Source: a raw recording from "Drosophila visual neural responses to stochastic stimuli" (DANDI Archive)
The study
The authors altered ion channel expression in single cell types of the fly motion-detection circuit and asked how the timing of inputs to the direction-selective T4 and T5 cells relates to the speed tuning of motion detection. T4 receives excitation from Mi1 and Tm3 and inhibition from Mi4 and CT1.

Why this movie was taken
It is one recording of many, from control and manipulated flies, collected to measure neuronal responses to visual stimuli. This living female Drosophila carries RNAi against the calcium channel cacophony in Mi1, while the imaged cells are Tm3 neurons in the optic lobe. Single panel: two-photon GCaMP6f fluorescence (930 nm excitation), brighter when calcium rises. The clip runs 0-59.69 s (195 frames, about 0.31 s apart), an excerpt of raw frames 1087-1866 of 11577. Four raw frames are averaged per frame, so fast events are blurred; times assume 13 Hz (the series header says 3 Hz, taken as an error). Contrast is fixed, with 1 px smoothing and 2x enlargement. Frames appear already motion-corrected; black margins, jumps and 11 re-shifted raw frames may remain. Bleaching is uncorrected. Horizontal stripes or uniform flicker are probably stray stimulus light. Scale and orientation are not recorded. What was shown during the clip, and when, is not stored. The clip was not chosen for its content and may be uneventful.

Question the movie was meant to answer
Does Tm3 fluorescence change during the clip, and if so where, when and with what time course?

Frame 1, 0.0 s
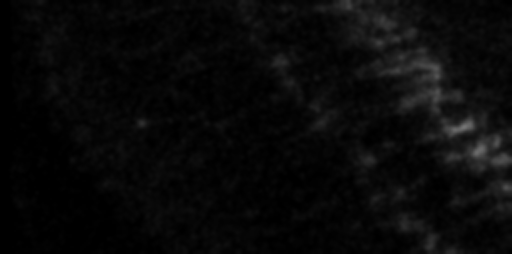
Tm3 neurons are columnar cells of the fly's optic lobe, repeated across the medulla so that neighbouring cells sample neighbouring parts of visual space. Each extends a process across the medulla, branching at particular layers, and continues to the lobula. From other work, Tm3 is an ON cell: brightening hyperpolarizes L1, which reduces its glutamatergic inhibition and lets Tm3 depolarize. Calcium then enters Tm3 terminals, which release acetylcholine onto T4 dendrites in medulla layer M10, alongside Mi1. Here RNAi targets the calcium channel cacophony in Mi1, which should weaken Mi1 transmitter release; the recording asks how Tm3, whose own channel is not targeted, signals in that altered circuit.

In this frame, Tm3 arbors form an oblique, brighter band of short parallel processes, with a second, fainter patchy band running roughly parallel to it. This is what layered columnar arbors should look like, though which layers these are is a guess without recorded orientation. GCaMP6f is dim in most of the neuropil and strongest in a few patches of the brighter band. Those patches may hold more calcium, but greater indicator expression, denser branching or better focus would look the same. One frame therefore gives only a starting point, neither rest nor response.

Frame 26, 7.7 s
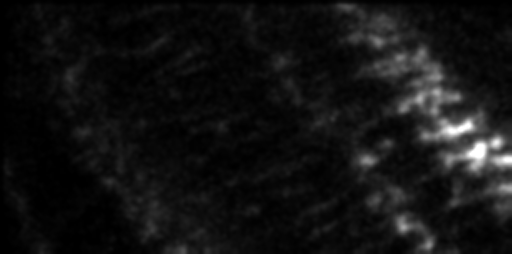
Tm3 calcium probably rises sharply across many neighbouring columns between 6.5 and 7.7 s, most strongly in the lower ones. The lower processes of the brighter band and the lower patches of the parallel band become about three times more fluorescent while keeping their shape and place; the upper arbors of the brighter band only about double. Before that, the same arbors rose slightly and unevenly around 2.5 s, then faded to their dimmest at about 6.5 s, so the climb took about a second.

Activity in adjacent columns together suggests a shared visual drive, such as brightening in part of the visual field, but the stimulus is unknown. The upper patches of the parallel band gain only about half again, which argues against uniform stray light. The lower stretch of a third, fainter arbor band roughly doubles too, as expected if whole Tm3 cells in the lower columns depolarize; a small focus shift could contribute.

If the rise is calcium, Tm3 remains excitable despite the Mi1 knockdown; without a control, whether the response is altered cannot be judged.

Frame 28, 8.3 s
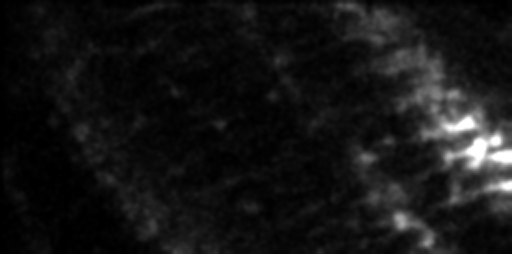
Tm3 columns now diverge: those at the lower end of the brighter band hold or raise their calcium, while those higher in the same band are already falling. The two lowest bright processes keep gaining signal through 8.0 and 8.3 s, and their more established neighbours stay near the display ceiling, which would hide further change. The upper arbors hold at 8.0 s, then fade by 8.3 s. Since Tm3 is retinotopic, a stimulus that differs across visual space, or reaches these columns later, could produce this, so the shared drive suggested earlier is probably not uniform.

Focus could also contribute, because the upper branches lose their fine outline as they dim and thin neurites between layers fade with them. A simple loss of focus, however, would not readily explain the lowest processes brightening. In the parallel band, one middle patch weakens while the lowest stay lit, so the decline is not confined to one layer.

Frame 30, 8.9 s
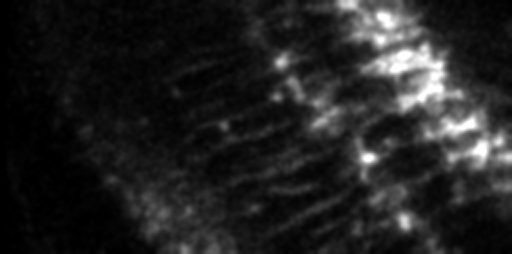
Tm3 calcium now appears to travel across the medulla columns as a wave, from the lower end of the brighter band toward the upper end. Between 8.3 and 8.6 s the mid-band arbors more than double while the uppermost rise only modestly; by 8.9 s the uppermost have more than doubled in turn, and the two lowest bright processes are fading. The parallel band follows the same order, its lower patches leading and its upper puncta lighting by 8.9 s. The front also runs along the columns: the lowest crossing neurites light at 8.6 s and the middle ones at 8.9 s, when the third band's lower stretch rises but its upper end stays dark.

Since each Tm3 cell spans these layers and samples one part of visual space, recruitment of whole columns in turn is what a bright edge or bar sweeping across the visual field would cause, although the stimulus is not recorded. A tilt of the tissue is less likely, because the arbors hardly shift sideways and it would have to follow the slanting columns through every layer.

The upper columns' brief fall at 8.3 s, just before they light, could reflect inhibition spreading from active neighbours or a darker part of the stimulus; focus could contribute.

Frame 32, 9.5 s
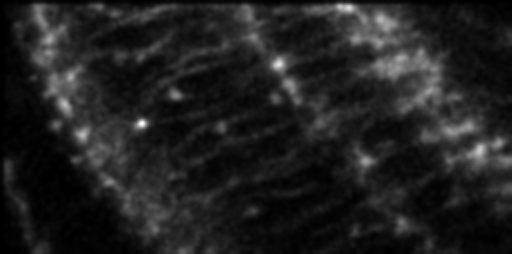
The wave of Tm3 calcium reaches the last columns in view as it leaves the earlier ones. The brighter band falls to roughly half its 8.9 s strength by 9.5 s, while the third band's upper end, dark until now, brightens more than fourfold and resolves into a line of puncta. The upper crossing neurites, two isolated puncta and a thin process beyond the third band light with it.

Opposite changes in two layers do not rule out whole-cell recruitment, because the columns run obliquely: the third band's upper end belongs to columns whose distal arbors lie near or beyond the upper edge of the view. The third band's lower stretch, in columns visible throughout, peaked at 9.2 s and is already fading.

Even along matched columns, the third band rises about 0.4–0.7 s after the brighter band. Calcium might build up later in those arbors, but saturation of the brighter band or a small depth shift could give the same lag. The arbors otherwise stay in place as they light, so a passing visual stimulus remains more likely than movement as the main cause.

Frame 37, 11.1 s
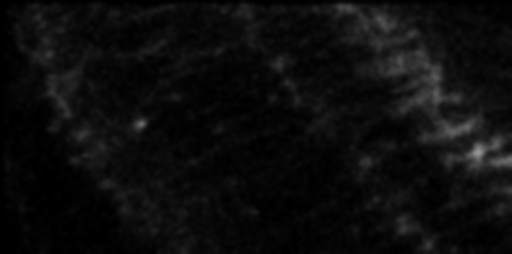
Tm3 calcium now probably clears after the wave, as fluorescence falls progressively across the layers over about 1.5 s. The third band drops most, to about a quarter of its 9.5 s level, losing half of its rise in about 0.9 s; the thin process beyond it and the neurites crossing between layers nearly vanish. The isolated bright punctum and the puncta of the parallel band dim in place, which fits calcium leaving the arbors rather than a sudden jump of the tissue.

The brighter band, which lit earlier, declines until about 10.5 s, then roughly holds before easing again. Its lowest processes stay lit, as do the lowest patches of the parallel band. Calcium could clear at different rates in different compartments, but a small focus drift or a second, weaker drive would look the same. This decay is therefore only an approximate measure of how fast a Tm3 response ends.

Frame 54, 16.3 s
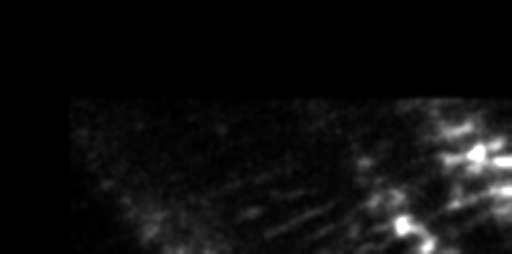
Tm3 cells in the lower columns raise their calcium strongly again between 15.7 and 16.3 s. Before that, fluorescence fell across all layers until about 12.9 s and stayed at its lowest level yet, as calcium settling toward rest would look. A slight rise across the view at 15.7 s comes first; by 16.0 s the lower processes of the brighter band have more than doubled again and the lowest parallel patch has tripled, while the upper arbors hardly change. By 16.3 s those low structures reach the display ceiling, and the third band's lower stretch and the lower crossing neurites brighten more modestly.

Brightening of one set of columns through several layers suits whole Tm3 cells depolarizing, probably to a stimulus in their part of visual space.

The wide blank margins at 16.3 s show that a large image offset was corrected in this frame. That could be movement by the fly or an error of the earlier alignment. It came after the brightening had started, and the arbors keep the shapes they had at 16.0 s, so it is unlikely to be the cause. The uppermost columns are now outside the view, so how far the response extends cannot be judged.

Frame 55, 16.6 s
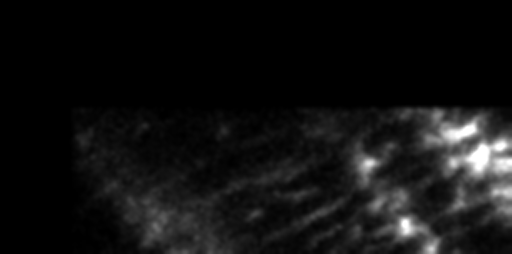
Tm3 activity moves up the columns: the lowest cells begin to fade as the next ones light. The bow-shaped arbor of the brighter band gains more than half again and reaches the display ceiling, and a previously faint patch of the parallel band, higher than the one lit before, becomes more than twice as bright. Meanwhile the lowest patch of that band and the lowest process of the brighter band weaken. The neurites crossing between layers and the third band's lower stretch brighten as well, as expected if whole Tm3 cells are recruited.

This is the same lower-to-upper order as at 8.6–8.9 s, so a stimulus crossing visual space in a similar direction is probable. The frame is still offset, with a slightly wider blank margin and a small leftover shift, and this blurs or alters some fine outlines. The main arbors, however, keep the form they had at 16.3 s, so the opposite changes in neighbouring columns are better explained by a travelling response than by the imaging plane passing through them. The upper columns remain outside the view.

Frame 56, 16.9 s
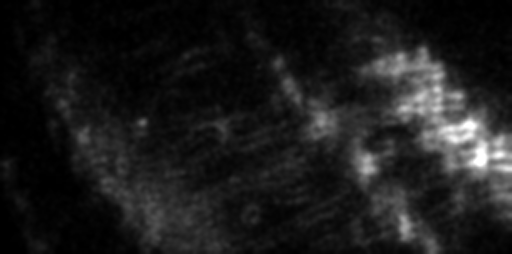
The wave of Tm3 activity has reached the middle columns. With the view restored, the bow-shaped and mid-band arbors and the middle patch of the parallel band are strongly lit, while the lowest process of the brighter band and the lowest parallel patch continue to fade. The uppermost columns, back in view, are still dim in the brighter band, the parallel puncta, the crossing neurites and the third band alike, as they should be if the wave has not arrived. The third band's middle and lower parts rise with the middle columns.

Many processes look doubled or finely striped, and a compact punctum between layers becomes a ring. Tm3 branches cannot remodel in 0.3 s; averaging raw frames caught at different positions probably made these copies, and also dilutes peak brightness. Single-branch changes cannot be trusted here, and part of the uppermost columns' dimness could come from blank margins in the average, but the order across columns continues that of the previous two frames.

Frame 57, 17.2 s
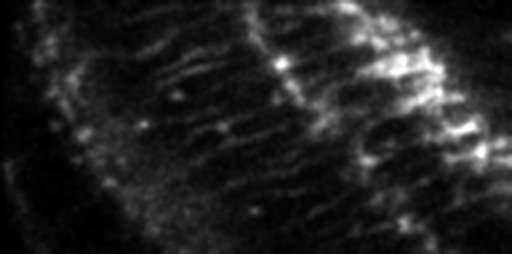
The wave of Tm3 calcium arrives in the uppermost columns. Their arbors brighten about fivefold in the brighter band and about fourfold in the parallel puncta and the third band, and the upper crossing neurites rise threefold, all within one 0.3 s step. At the same time the lower columns fall: the bow-shaped arbor, the lowest processes of the brighter band and the low patches of the parallel band all lose a quarter or so. Tm3 fluorescence thus passes from lower to upper columns across every layer, as a stimulus moving over the retinotopic map would drive it.

The arbors are again sampled steadily enough to resolve single branches. Doubled processes in the brighter band merge, and the ring between layers collapses to one compact punctum, which supports the position averaging seen at 16.9 s. Merging split copies and removing blank strips from the average would inflate the step in the upper columns, so its size is uncertain. It cannot explain the simultaneous fall below.

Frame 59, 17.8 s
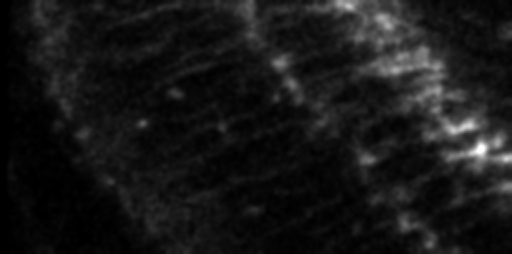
Tm3 calcium probably clears behind the wave. The mid-band branches of the brighter band go from near the display ceiling to roughly half that in two 0.3 s steps, and the parallel band's brightest punctum halves with them, while the arbors keep their positions and main shapes. The uppermost columns, reached last, still rise slightly at 17.5 s in the brighter band and third band and fall only by 17.8 s. That delay is expected if each column has its own brief response, and the speed suits GCaMP6f after calcium entry slows.

The lowest bright processes behave differently: they dip at 17.5 s, then hold by 17.8 s, already close to the level they keep between responses. Dense labelling could make that level high, or they may still receive some drive.

Mid-band outlines soften and the isolated punctum near the third band holds at 17.8 s, so a small depth shift may add to the fall; it is not an exact Tm3 decay time.

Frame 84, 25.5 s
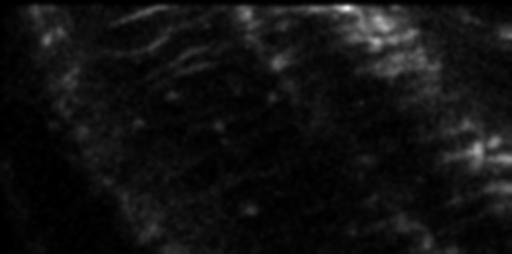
Tm3 calcium probably returns toward baseline, drifts up and down once, and then rises abruptly in the uppermost columns. By 19.1 s every layer has dimmed while the arbors keep their positions, supporting calcium clearing. The lowest bright processes fall too, so any longer drive to them was brief; staying brightest throughout the trough may reflect dense labelling.

After a low phase until about 22 s, fluorescence climbs slowly to a modest peak at about 24.6 s. The lower and middle arbors of the brighter band about double and the upper ones peak with them, so this is not a sweep from column to column. Most then fade by 25.2 s.

At 25.5 s a different event begins: the uppermost brighter band, the upper parallel puncta, the third band's upper end and the upper crossing neurites all more than double in one 0.3 s step, while the middle and lower arbors keep falling. Brightening of one end of the map through every layer suits whole Tm3 cells responding to a local stimulus. A slight change in tilt could add to it.

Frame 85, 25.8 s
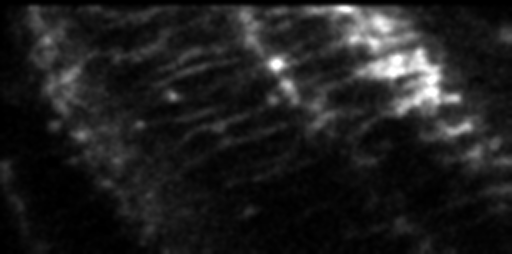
Tm3 activity spreads down from the uppermost columns into the middle ones. The mid-band arbors jump several-fold to the display ceiling in one 0.3 s step, and the parallel band's upper puncta, the neurites crossing between layers and the third band rise with them, so whole Tm3 cells are probably depolarizing together. GCaMP6f can rise this fast. The lower columns have not joined: the cross-shaped process lower in the brighter band nearly vanishes and the lowest parallel patches stay dark.

The order is upper to middle, opposite to the waves at 8.6–8.9 and 16.3–17.2 s, as a stimulus crossing the visual field the other way would give. The lower columns dim just before their neighbours light, as the upper ones briefly did at 8.3 s; inhibition from the active surround or a darker part of the stimulus could do this.

Sharper edges and newly visible neurites are expected when dark branches fill with signal, and the arbors keep their positions, so a shift of the imaging plane is not needed, though a small one could contribute.

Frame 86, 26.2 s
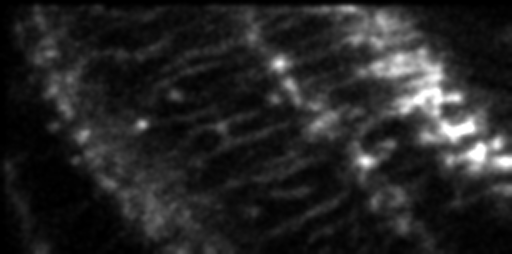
The wave of Tm3 calcium reaches the lower columns as the upper ones begin to fade. The lower processes of the brighter band rise two- to threefold to the display ceiling in one 0.3 s step, and a low patch of the parallel band brightens about fourfold. Fine lower neurites and the third band's lower stretch rise with them, while the uppermost arbors lose about a quarter of their signal.

The three layers of a given column rise within about 0.2 s of one another, so the delay lies between columns rather than between layers. That is what recruitment of whole Tm3 cells along the retinotopic map predicts. A tilting tissue would have to bring every layer of one column into focus together and then the next, with no sideways shift, which is less likely.

The direction, upper to lower, is the reverse of that at 8.6–8.9 s and 16.3–17.2 s, so the stimulus probably moved the other way across visual space. The lowest columns at the edge of the view are only starting to brighten.

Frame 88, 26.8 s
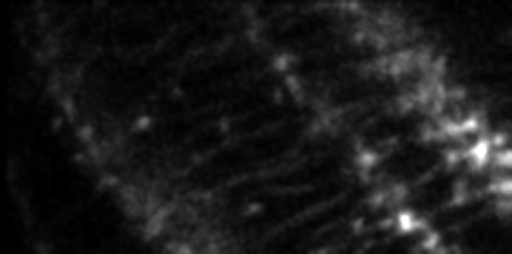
Tm3 calcium is probably falling in the upper and middle columns, while the last columns to brighten, at the lower edge of the view, briefly join in. The mid-band arbors drop to about two-thirds of their 26.2 s level by 26.5 s and to under half by 26.8 s, and the third band, the parallel band's upper puncta and the crossing neurites fade with them. In the opposite direction, the parallel band's lowest patch triples to near the display ceiling by 26.5 s, along with a neighbouring low process of the brighter band; both then start to dim.

The bow-shaped and triangular lower processes hold at 26.5 s and weaken by 26.8 s with their outlines kept, which suits calcium clearing. Recruitment thus completes its passage from the uppermost to the lowest columns in about a second, each column staying bright for well under a second before it fades. The softening of the upper arbors as they dim is mostly loss of signal, though a slight depth shift is possible.

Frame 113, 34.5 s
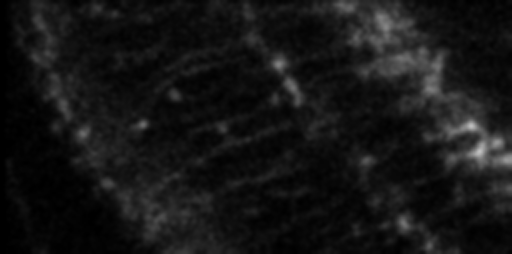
Tm3 cells in all columns raise their calcium together at about 27.7 s, and fluorescence then stays well above its earlier resting level. After a trough at 27.4 s, signal across the view doubles in one 0.3 s step and is nearly threefold by 28.0 s. Upper and lower columns, and all three bands, rise within about 0.1–0.2 s of each other, including the lowest parallel patch. Unlike the travelling waves before it, this suits a stimulus that changes over the whole visual field at once.

The signal falls again by 30.8 s, most in the lowest columns and the parallel band, while arbors such as the bow-shaped process keep their main outlines, which favours calcium clearing. It settles at about twice the level seen near 20–22 s, with the upper brighter band and third band most raised, so continuing drive is probable. From about 28.6 s some upper branches look slightly different, so a small depth shift may also contribute.

Around 33.2–33.8 s the parallel band's upper puncta double and the lower columns brighten, while the third band does not; by 34.5 s most have eased slightly. The layers are therefore not locked together.

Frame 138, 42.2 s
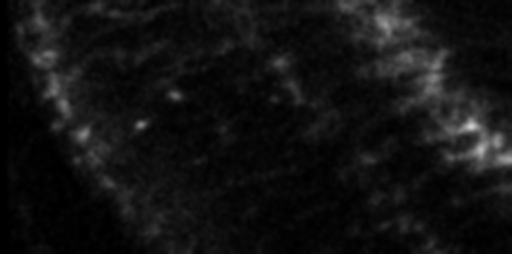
Tm3 calcium probably steps up in all columns at about 35 s, stays elevated for about 4 s, then falls. Between 34.5 and 35.1 s fluorescence across the view rises by about 40%, and the brighter band, parallel band, lower columns, third band and crossing neurites all join within two frames. So abrupt and widespread a step suits a change in the stimulus over the whole field. The middle arbors and bow-shaped process peak briefly at 38.2 s; their altered side branches suggest that a small shift may add to that peak, and the parallel band's lowest puncta are already weakening.

Between 38.8 and 39.7 s most of the gain is lost, and the brighter band then stays low, though still above the resting level before 25 s. Its main branches keep their shape and place, which supports calcium clearing.

The layers end differently. The parallel band drops well below its 34.5 s level and the middle and lower crossing neurites fade, while the third band's puncta hold the level they gained. Calcium may decay more slowly in those arbors, or a slight depth difference may favour them; the movie cannot separate the two.

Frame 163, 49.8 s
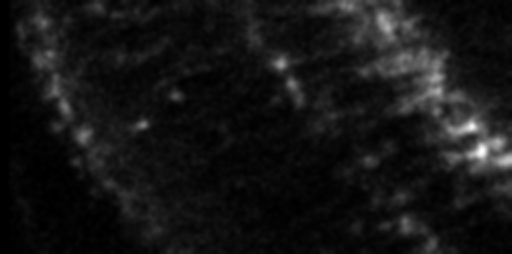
Tm3 calcium probably steps up again in all columns at about 44 s and stays elevated for about 5 s. A brief rise at 43.1 s is followed by a low point in nearly every layer at 43.4–43.7 s. By 44.3 s fluorescence across the view is about 60% higher: the brighter band, crossing neurites, third band, the parallel band's upper puncta and its lowest patch all rise. This onset comes about 9 s after the one near 35 s, so a repeating whole-field stimulus is possible. The parallel band's upper puncta had already gained some signal since 42.2 s, so the layers are not perfectly together.

Within the elevated phase the layers peak at different times. The parallel band's upper puncta are brightest near 47 s and then fade, while the brighter band's bow-shaped process and its neighbours reach a second peak at 48.3–48.9 s, some near the display ceiling, and partly decline by 49.8 s. The third band recovers steadily to its 42.2 s level. Main outlines persist throughout, which favours calcium, perhaps differing between compartments, but small depth shifts could also separate the layers.

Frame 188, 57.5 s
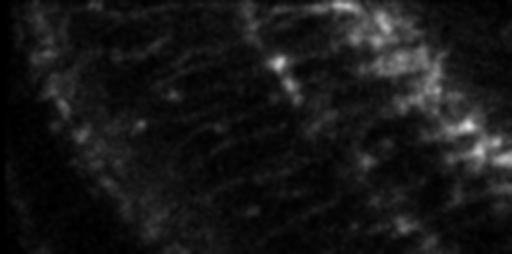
Tm3 calcium probably falls for about 3.7 s, then steps up once more in all columns at about 53.8 s. By 53.5 s every layer is low: the brighter band is at a little over half its 49.8 s level, and the third band at half, while the bow-shaped process and the arbors above it stay recognizable. That favours calcium clearing over displacement. In the next 0.3 s, fluorescence across the view rises by about half, with the upper brighter band, the parallel band's upper puncta, the lowest columns, the third band and the crossing neurites joining together.

This is the third such step, about 9–10 s after the previous one, which strengthens the idea of a stimulus repeated over the whole field, although none is recorded. Signal then stays raised with smaller ups and downs, dipping at 56.3 s and regaining strength by 57.5 s. The parallel band's upper puncta stay bright throughout, so the dip is mainly in the brighter and third bands. Small focus changes may contribute to such differences between layers.

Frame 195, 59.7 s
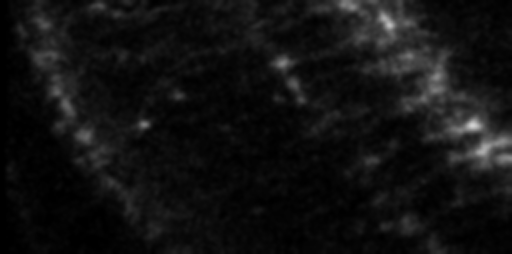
Tm3 calcium probably peaks at 57.8 s and then falls in two stages over about 1.3 s, bringing the elevated phase toward its end. The upper brighter band, the parallel band's low patches and the crossing neurites weaken by 58.2 s; the bow-shaped process holds until 58.8 s and then drops with everything else in the brighter and parallel bands by 59.1 s. By 59.7 s the mid-band arbors have lost about 40% of their peak signal but remain recognizable, as expected if calcium clears. The lowest column at the edge of the view loses more than half, while the bright processes above it lose less, perhaps because of denser labelling.

The third band does the opposite: its puncta tighten into a clearer line and brighten slightly. Calcium may clear more slowly there, or a small depth shift may favour it.

Over the clip, Tm3 responds in two ways: three brief waves passing from column to column, then synchronous steps roughly every 9–10 s on a raised level. Tm3 therefore probably remains responsive, but an unrecorded stimulus and no matched control leave the effect of Mi1 knockdown undetermined.

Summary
Tm3 neurons are columnar cells that, from other work, respond to brightening and release acetylcholine onto T4 dendrites, with arbors in medulla layers M1 and M5 and outputs in M9/10 [PMC6845231, PMC5435463]. The three bands seen here may be those layers, linked by neurites running along the columns. During the first 27 s, Tm3 fluorescence is mostly low, with a slow modest rise peaking near 24.6 s, and is interrupted by three travelling waves. Two pass from lower to upper columns (about 7.7–9.5 and 16.0–17.5 s), the third from upper to lower (25.5–26.7 s). Each crosses the view in one to two seconds and engages whole columns in turn. At about 27.7 s all columns then brighten together. Fluorescence stays at roughly twice its earlier level and steps up again near 35, 44 and 53.8 s, each time for about 4–5 s. Tm3 probably stayed responsive despite Mi1 knockdown.

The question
Yes: Tm3 fluorescence changes strongly, in all layers. In the waves, individual arbors rise two- to eightfold within one or two 0.3 s frames and lose half their gain in about 0.5–1 s. The front follows the slanting columns, and in the third wave the layers of one column rise within about 0.2 s. The rise at 27.7 s occurs within 0.1–0.2 s everywhere and multiplies the view's signal almost threefold. Later steps add roughly 40–60%, on a cycle of about 10 s. A control fly and three other flies of this dataset, two with the same knockdown, also cycle at about 10 s, so visual drive is likely. The arbors stay in place, so movement is not the main cause. The image offset at 16.3–16.9 s began after brightening had started, and whether the fly moved or alignment failed is unknown. Saturation, averaging and small depth shifts limit amplitudes and kinetics. Stimulus locking and the knockdown's effect cannot be tested without stimulus times and matched recordings.

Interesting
1. Three waves cross the columns, two in one direction and one in reverse. Bright edges or bars moving across the retinotopic map in different directions would explain this. Moderate to high confidence in the waves, moderate in the cause; align the recording to the stimulus log and map each column's receptive field.

2. Columns ahead of a wave dim just before they light, at about 8.3 s in the upper columns and 25.2–25.8 s in the middle and lower ones; at 16 s it is hardly visible. This could be inhibition from active neighbours, or a darker part of the stimulus. Low confidence, since focus or ordinary decay may contribute; show isolated bright bars on a grey background, with and without blocking GABA receptors.

3. After 28 s the third band often parts from the others, holding its signal after 39.7 s and after 59 s while the parallel band falls. If the third band holds the output arbors, calcium there might clear more slowly or be controlled locally. The mismatch is fairly certain, its cause is not; image all layers of sparsely labelled Tm3 cells with a calcium-insensitive marker.

